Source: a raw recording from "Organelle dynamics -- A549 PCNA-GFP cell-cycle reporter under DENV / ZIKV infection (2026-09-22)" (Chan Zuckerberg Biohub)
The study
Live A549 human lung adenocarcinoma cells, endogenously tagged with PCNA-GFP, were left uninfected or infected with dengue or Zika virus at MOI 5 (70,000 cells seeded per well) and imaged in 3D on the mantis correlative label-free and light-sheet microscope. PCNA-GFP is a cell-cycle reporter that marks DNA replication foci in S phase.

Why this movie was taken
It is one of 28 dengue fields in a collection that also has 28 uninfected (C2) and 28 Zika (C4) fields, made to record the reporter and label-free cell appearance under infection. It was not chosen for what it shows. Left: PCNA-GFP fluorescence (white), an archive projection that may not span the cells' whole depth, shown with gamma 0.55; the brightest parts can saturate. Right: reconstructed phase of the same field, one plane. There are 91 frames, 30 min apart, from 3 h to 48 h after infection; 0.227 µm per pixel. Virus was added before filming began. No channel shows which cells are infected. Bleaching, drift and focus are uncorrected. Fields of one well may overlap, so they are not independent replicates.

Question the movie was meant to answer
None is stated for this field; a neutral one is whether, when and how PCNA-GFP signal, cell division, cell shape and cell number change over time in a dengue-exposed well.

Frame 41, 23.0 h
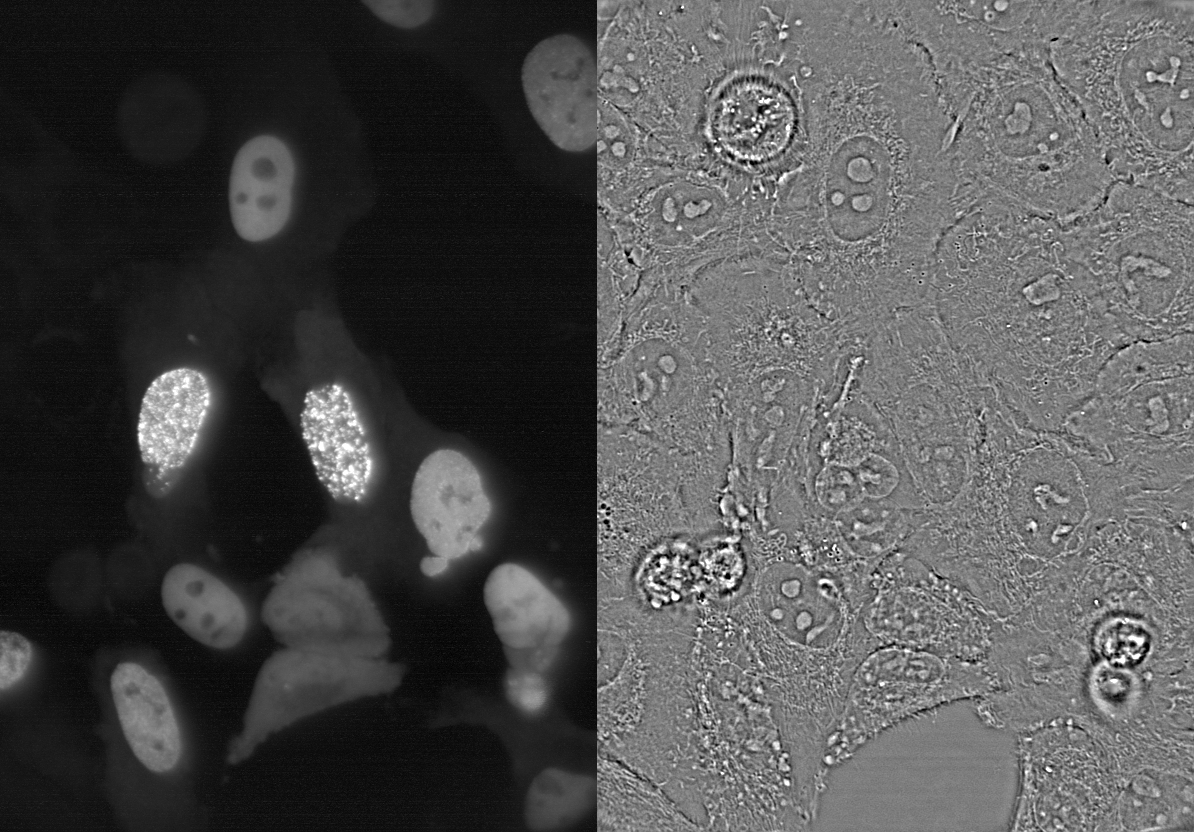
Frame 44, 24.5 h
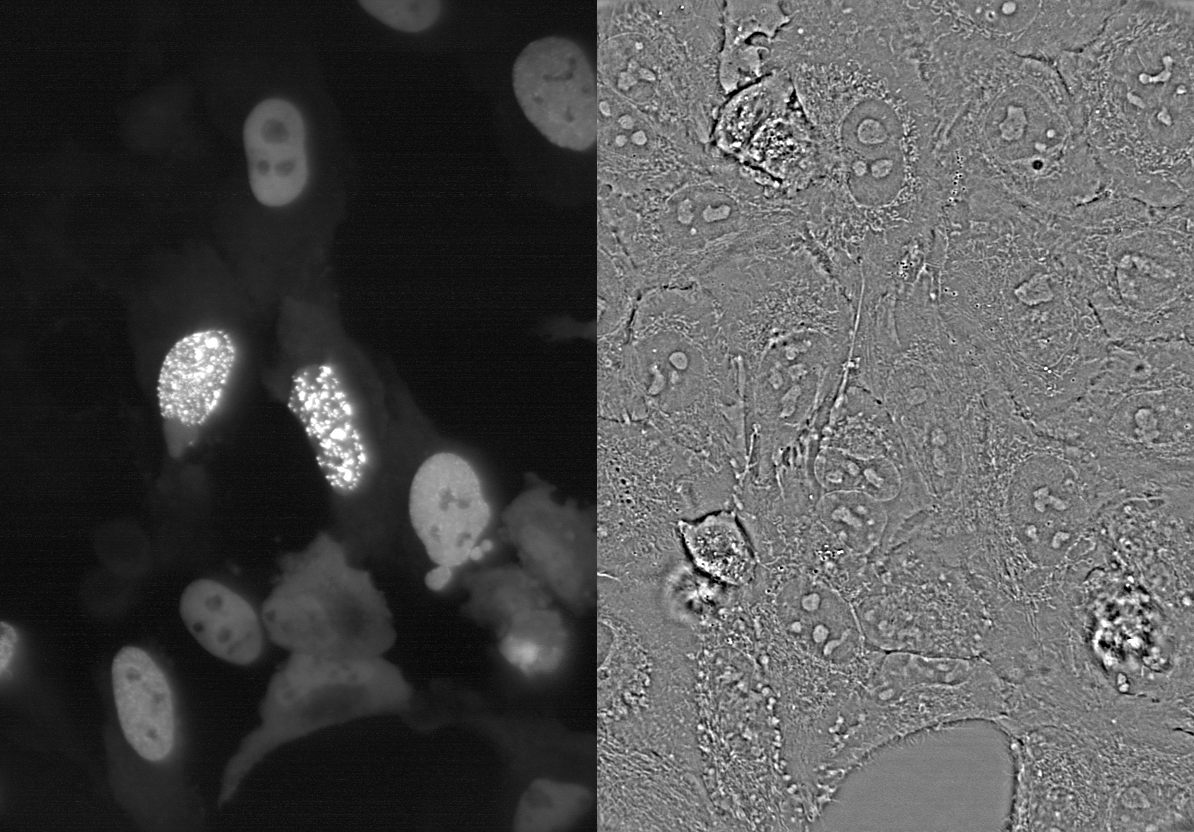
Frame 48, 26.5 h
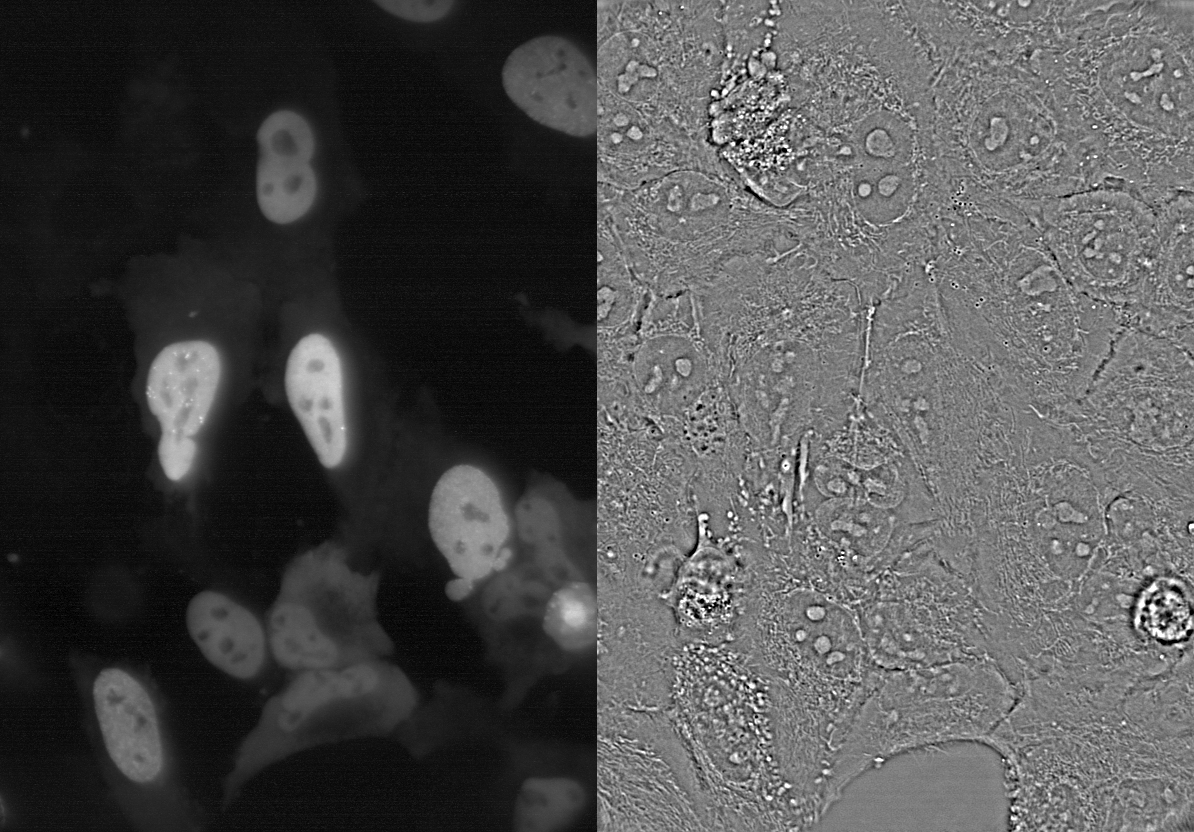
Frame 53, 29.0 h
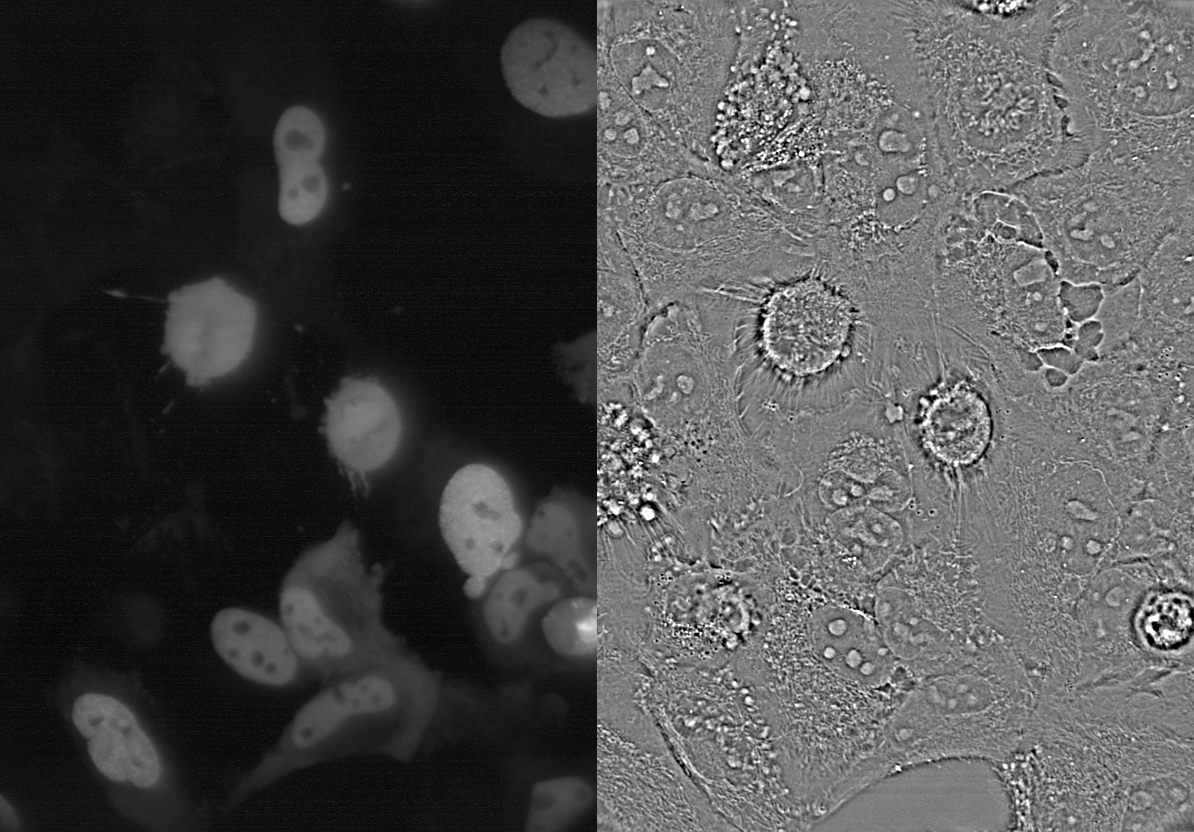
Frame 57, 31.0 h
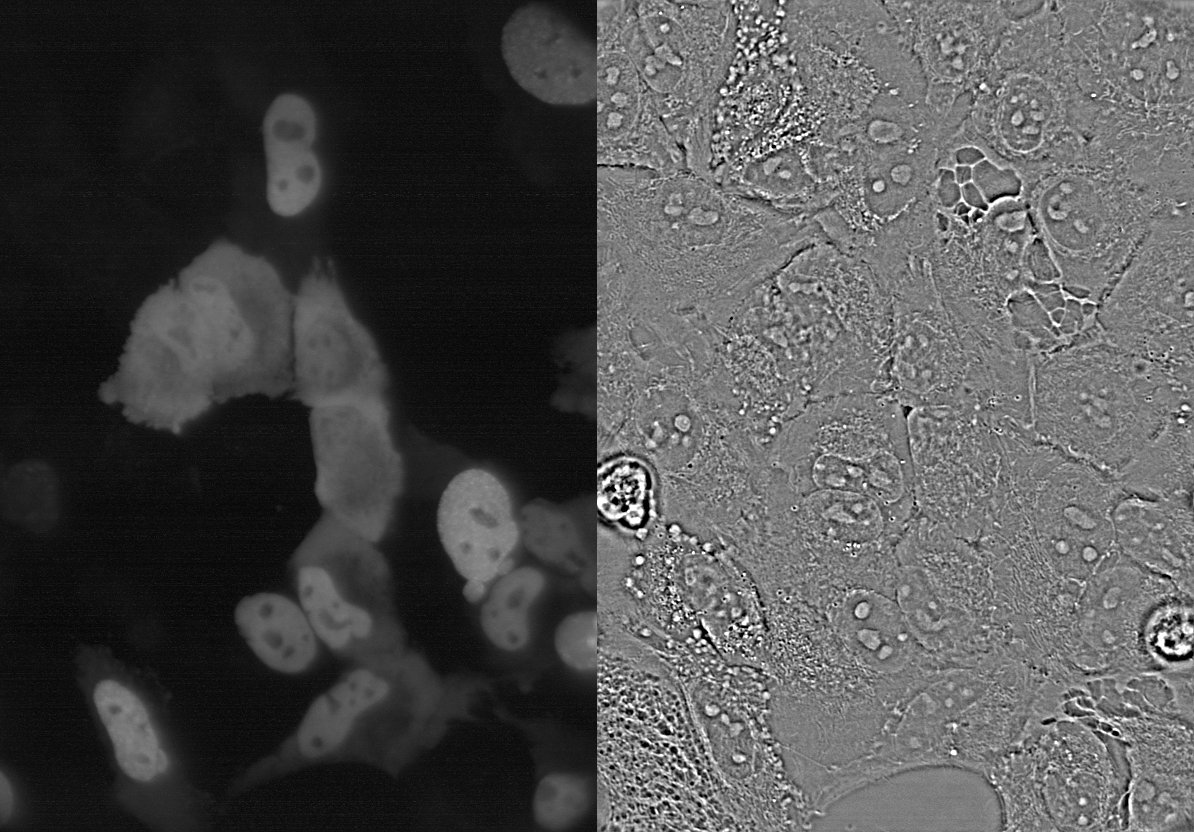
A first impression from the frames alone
A persistent PCNA-excluding zone indents the nucleus into a crescent in late-born daughters. Seen: a rounded, granular zone dimmer than the surrounding cytoplasm sits beside the nucleus. It persists for 10 h or more while the nucleus becomes a crescent. A similar dim zone lies beside the nucleus of an elongated cell at 3.0-4.5 h but becomes inconspicuous over the next few hours. The zone itself may thus be normal after division, and its persistence the unusual part. Known: flaviviruses remodel perinuclear ER in other cells. Inference: the zone could be a viral replication compartment, a Golgi or centrosome-centred organelle mass, or an aggregate.

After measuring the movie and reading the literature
Dim body beside nucleus dents dengue-exposed daughter cells
In one dengue-exposed field, four measured cells born late in the film each have a rounded patch beside the nucleus that is dimmer than the cytoplasm around it, next to a bean-shaped or cupped nucleus; this resembles a known virus-made membrane compartment, but no test of infection or of what the patch contains could be made.

The deciding test cannot be run: nothing in these movies marks virus, ER or infected cells. What can be said is what the dim patches look like and where they occur.

Newborn A549 cells carry much PCNA-GFP in the cytoplasm, so a large body that excludes soluble protein appears as a dim patch. Four of four measured late daughters in this field show one. Other daughters born in the field were not measured. The patch lies beside the nucleus, and the peak ratio of outer cytoplasm to patch is 1.6-2.3 per cell. In one cell (D) it measures about 119 um2 at 34 h, lasts from about 32 h to the end at 48 h, and coincides in phase with a granular, smooth-edged body. Three nuclei are concave and one cupped, by eye. Persistence is not uniform: B's patch is faint by 35 h, A's contrast falls to 1.1-1.2 by 39-41 h, and the dim oval just after the second division may partly be the re-forming nucleus.

The comparison is suggestive only. The pattern is clear in one of three dengue fields, weak in another and absent in the third. The one Zika field shows similar bodies by eye, but one of its three measured cells is weak. Neither of two uninfected fields shows a persistent rounded body, though mildly notched nuclei occur late. Every automatic measure failed to separate conditions: 45 basins in this movie against 43 in one control, 14 of 19 dengue lines but also 4 of 22 control lines at a ratio of 1.4 or more, and solidity contours that were unreliable. Each condition is one well, and my lines were placed unblinded. Projection, shadow or overlap can create such dips and did so in a control; the phase image argues against that for D.

The best explanation, at about 60%, is the flavivirus replication compartment. Fixed-cell work reports ER gathered into one mass beside the nucleus, with the nucleus typically distorted, for Zika, and similar viroplasms for dengue serotype 2 (PMC8699624). Live ER imaging gives compartments of 50-300 um2, and one-sided clustering is known in A549 with Zika and West Nile virus. Against it, a weaker fading patch exists at 3 h, which suggests an ordinary organelle-rich region in at least that cell. Cause, and whether the body pushes the nucleus, are untested.

So this is mostly a live view of something known. What may be left as new is the reporter's exclusion as a readout, and the timing after division in four cells. Fixing after filming and staining for dsRNA, NS3, ER and Golgi would settle identity. No paper comes with this record.

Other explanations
(1) Ordinary centrosome/Golgi/ER-rich region made visible by cytosolic PCNA, about 20%. For: the 3-4.5 h cell; notched nuclei in uninfected daughters. Against: no persistent rounded body in uninfected daughters with bright cytosolic PCNA.
(2) Stress or degenerative aggregate not specific to replication, about 15%. For: many cells die here and C rounds up. Against: D carries it for about 16 h. Overlaps the leading explanation if aggresome-like.
(3) Imaging or geometry artefact, about 5% for D. The fluorescence is a projection that may not span the cell, so a thin or out-of-slab region, a shadow or an overlapping neighbour can give a dim patch. This did occur in the control: a dip of 1.73 on a straight shadow-like band and 1.66 ending near a bright overlapping edge; 1.41 and 1.48 cross or approach cell or nuclear borders. For D it is unlikely, because the same smooth-edged body appears in the independent phase plane and moves with the cell for many frames; A, B and C lack as clear a phase counterpart.

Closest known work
PMC8699624 (opened, passages read) is nearest: in fixed human SNB-19 cells ZIKV gathers most ER into one toroidal or spherical viroplasm beside the nucleus, 'the nucleus is typically distorted', and DENV-2 forms similar viroplasms, apparently more slowly. Same: position, shape, nuclear distortion, timing. Differs: fixed and stained, other cell line, no exclusion of a soluble reporter, no timing from division.
PMC13288479 (opened, passages read): WNV and ZIKV vesicles cluster on one side of the nucleus at the MTOC in A549, aggresome-like. Same cell line; dengue and nuclear shape not in the passages read.
PMC10754076 (opened, passages read): live ER imaging of perinuclear replication compartments, 50-300 um2.
PMC13517270 (opened, passages read): ZIKV NS3 alone makes a similar structure.
PMC8435300 (abstract only): Zika factories of deranged ER.
Left as possibly new: live view by exclusion of endogenous PCNA-GFP, with timing from division, in four cells.

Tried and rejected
All automatic tests failed to separate conditions. Closed-basin detection: 45 detections in the main movie, 43 in control C_2_0010, 9 in control C_2_0028, 37 in Zika, 6 and 1 in the other dengue fields; inspected examples include cell gaps and nucleoli, and it misses A and B. Nuclear segmentation: first merged cytoplasm; the second hit its size cap often and its overlays were never checked. Line ratio: not specific, 4 of 22 control lines reach 1.4, and lines were hand-placed unblinded. Repeated frames were excluded in four movies only.

